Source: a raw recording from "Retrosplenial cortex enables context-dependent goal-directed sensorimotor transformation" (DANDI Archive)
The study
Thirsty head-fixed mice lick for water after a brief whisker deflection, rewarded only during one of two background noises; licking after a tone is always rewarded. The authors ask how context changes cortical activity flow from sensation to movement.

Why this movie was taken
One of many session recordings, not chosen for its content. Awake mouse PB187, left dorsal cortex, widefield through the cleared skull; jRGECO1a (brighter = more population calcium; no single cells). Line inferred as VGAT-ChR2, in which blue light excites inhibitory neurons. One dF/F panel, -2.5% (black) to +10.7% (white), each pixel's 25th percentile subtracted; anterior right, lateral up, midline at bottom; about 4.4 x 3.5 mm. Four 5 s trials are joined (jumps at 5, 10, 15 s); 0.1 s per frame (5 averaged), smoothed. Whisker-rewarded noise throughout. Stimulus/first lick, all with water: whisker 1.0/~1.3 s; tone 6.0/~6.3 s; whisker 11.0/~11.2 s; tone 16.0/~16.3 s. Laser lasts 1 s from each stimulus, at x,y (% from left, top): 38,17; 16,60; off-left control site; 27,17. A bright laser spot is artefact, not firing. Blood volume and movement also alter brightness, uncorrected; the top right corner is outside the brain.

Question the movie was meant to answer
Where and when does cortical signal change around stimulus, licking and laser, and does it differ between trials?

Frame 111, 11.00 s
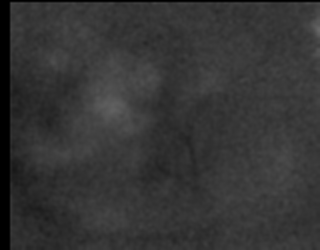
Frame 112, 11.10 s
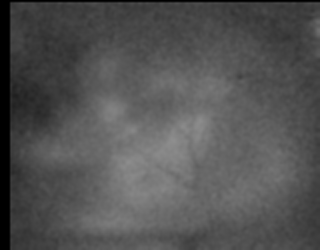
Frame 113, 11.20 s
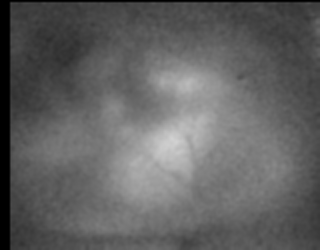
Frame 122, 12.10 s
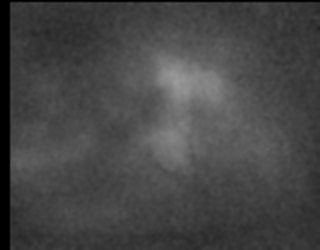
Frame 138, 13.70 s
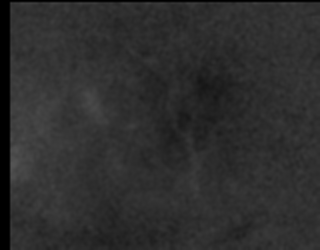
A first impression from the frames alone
A wave of troughs follows earlier activity from region to region with a lag of about 2 s. Seen: after licking in trial 3, the low zone is in lateral somatosensory cortex at 13.0 s, in the former orofacial focus at 13.7-14.2 s, and in the medial territory at 14.7 s. The latter two regions had been active in the same order (orofacial strongest 11.3-12.1 s, medial surge about 12.4-12.6 s), each roughly 2 s or more earlier. The notes treat these lows separately. Inference: this may be a delayed shadow of earlier activity. A blood-volume rise absorbing fluorescence on a seconds scale fits; local fatigue or active post-movement inhibition would be neural alternatives. If haemodynamic, many late troughs in this movie can be predicted from earlier activity.

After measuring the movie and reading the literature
Dark patches after licking: no repeatable delayed wave
After one rewarded lick, small dim patches appear one after another in three regions of the mouse cortex. The sequence with a fixed delay did not repeat in the other lick trials, and similar patches are more frequent before stimuli and in trials without licking.

What cannot be tested comes first: this mouse has no simultaneous reflectance or spike recording, so blood volume and reduced firing cannot be separated directly.

The reader saw dark patches pass, after the third trial's lick, from lateral somatosensory to orofacial to medial limb territory, and suggested a shadow of activity about two seconds earlier. The patches exist, in that order, in one of four trials: about -1.1% at 12.9 s, -1.0 to -1.3% at 13.7-14.2 s and -1.15% at 14.6-14.7 s.

A fixed-lag wave does not hold. The medial patch is back at rest: it was equally dark before the stimulus. The zero set by the clip's percentile makes it look like a trough. The lag is 0.7 s laterally and about 1.9-2.0 s elsewhere. The deepest late low, posterior-lateral at 14.4 s, followed little activity. Activity timing predicts trough timing in 1 of 4 trials, and the fixed-lag sequence appears in 0 of 3 other movies able to test it, although one of them keeps the regional order in 3 of 3 bouts with shorter lags.

If lows were delayed shadows of lick activity they should be commoner after licking. They are rarer: 0.76 per second late after the stimulus in lick trials, 1.75 before stimuli and 2.42 in no-lick trials, and only 9 of 17 late lows lay where activity had been above the median two seconds earlier. In the no-stimulus trial of the same mouse, dark patches move and turn bright within fractions of a second. Trial 2 had an equally strong orofacial response without a dip below its pre-stimulus level.

Several results go the other way. In trial 3 the orofacial and medial lows do lie where earlier activity was high (95th and 99.7th percentile). The two-second lagged weight is negative in 4 of 12 trials, including trial 3, and clearly positive in none. The sign in trial 3 changes with the reference. A dark vessel line grows at 12.4-13.1 s, indicating vascular change or movement, though it is gone before the later lows. An injected shadow of gain 0.3 would have been noticed; a weaker one would not necessarily be.

The likeliest account is return to rest plus brief low-signal episodes that need no lick, with a weak vascular component possible. Neural origin is inferred. The counts cover two mice and a handful of trials and should not be extended further.

The source-paper passages read do not discuss late troughs and describe no haemodynamic correction. The nearest opened paper, PMC8285666, already reports both vascular and neural dips in a whisker-lick task. What is left as new is a chance-compatible order of small lows in one trial.

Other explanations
1. Delayed blood-volume shadow of local activity (about 20% as the main cause; some vascular contribution is very likely). For: no haemodynamic correction; a dark vessel line peaks at 12.5 s and reverses by 13.6-14.8 s; trial 3 timing correlation; negative lagged weights in 4 of 12 trials. Against: each pixel's delayed activity predicts the late picture positively under the pre-stimulus reference (trial means 0.67, 0.58, 0.31, 0.64 for a 2 s kernel), though slow decay and ongoing activity could hide a negative shadow; injecting a shadow of gain 0.3 moves the trial-3 weight from -0.057 to -0.141, so a weaker shadow is not excluded; trial 2 had an orofacial peak near 7% and no dip below its pre-stimulus level by trial end; the vessel line is gone by the later lows. Fast recovery argues against a purely vascular low but not against a slow component beneath it. The vessel line may also be brain movement.

2. Post-movement inhibition or fatigue (about 10%). For: orofacial and lateral lows below the pre-stimulus level also come late in trials 1 and 4. Against: there they coincide with medial activity of about 6%, and similar lows need no lick. Opposition to the medial focus is untested.

3. Noise, motion or the percentile reference alone (about 5%). Lows are near 1% and the zero depends on the clip, but they are spatially coherent for several frames.

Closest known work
Nearest: PMC8285666 (opened by keyword). Whisker-to-lick task; negative intrinsic signals about 1 s after a visual stimulus in visual cortex of both RCaMP and tdTomato mice, and a brief orofacial suppression after the whisker stimulus confirmed with spikes. Same: dips of vascular and of neural origin in this kind of recording. Differs: averages, about 1 s or earlier, before licking, no regional sequence after licking.
PMC12119086 (opened by keyword): GFP shows haemodynamic changes as large as sensor signals, varying by region. Same confound, different task.
PMC5003860 (opened by keyword): haemoglobin cross-talk in widefield fluorescence and its correction; general principle.
PMC4922613 and PMC10592480 (abstracts only): local and global haemodynamics, and simultaneous neuronal and haemodynamic imaging, in awake mice.
Left as new: only the order of three small lows in one trial, which did not repeat with the stated lag.

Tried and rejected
Trough-time maps against three activity-time measures with spatial-shift nulls: positive in 1 of 4 trials. Delayed kernels peaking at 1-3 s: positive under the pre-stimulus reference; under the percentile reference trials 2 and 3 give negative late values (2 s kernel, 4.4-4.9 s into the trial: -0.43 and -0.29), trials 1 and 4 strongly positive. Shadows borrowed from other trials correlate similarly (0.11-0.69), so the match is not specific. Lagged regression depends on reference: +0.004 for trial 3 in a check, -0.057 in checks. Injected-shadow control shows sensitivity at gain 0.3; a weaker shadow was not tested. Vessel template. Event counts and bootstrap; the bootstrap resamples space, not trials, so its intervals are narrow. Correction to the first draft: medial recovery is not uniform; the anterior medial ROI stays at -0.78% at 14.9 s while the posterior rises to +0.54%.

Processing: the percentile subtraction over four joined trials sets the zero, and makes the medial return to rest look like a trough because surges in trials 1 and 4 raise that pixel's range; black there does not mean below rest. Excerpting cuts trials at 5 s, truncating late minima. Averaging to 0.1 s and 0.8 px smoothing cannot create a seconds-long sequence. Black clipping is 3.5% of pixels in the main movie (includes the blank margin; medial pixels clip at 5.0-5.1 s); the tdTomato movie is heavily clipped.

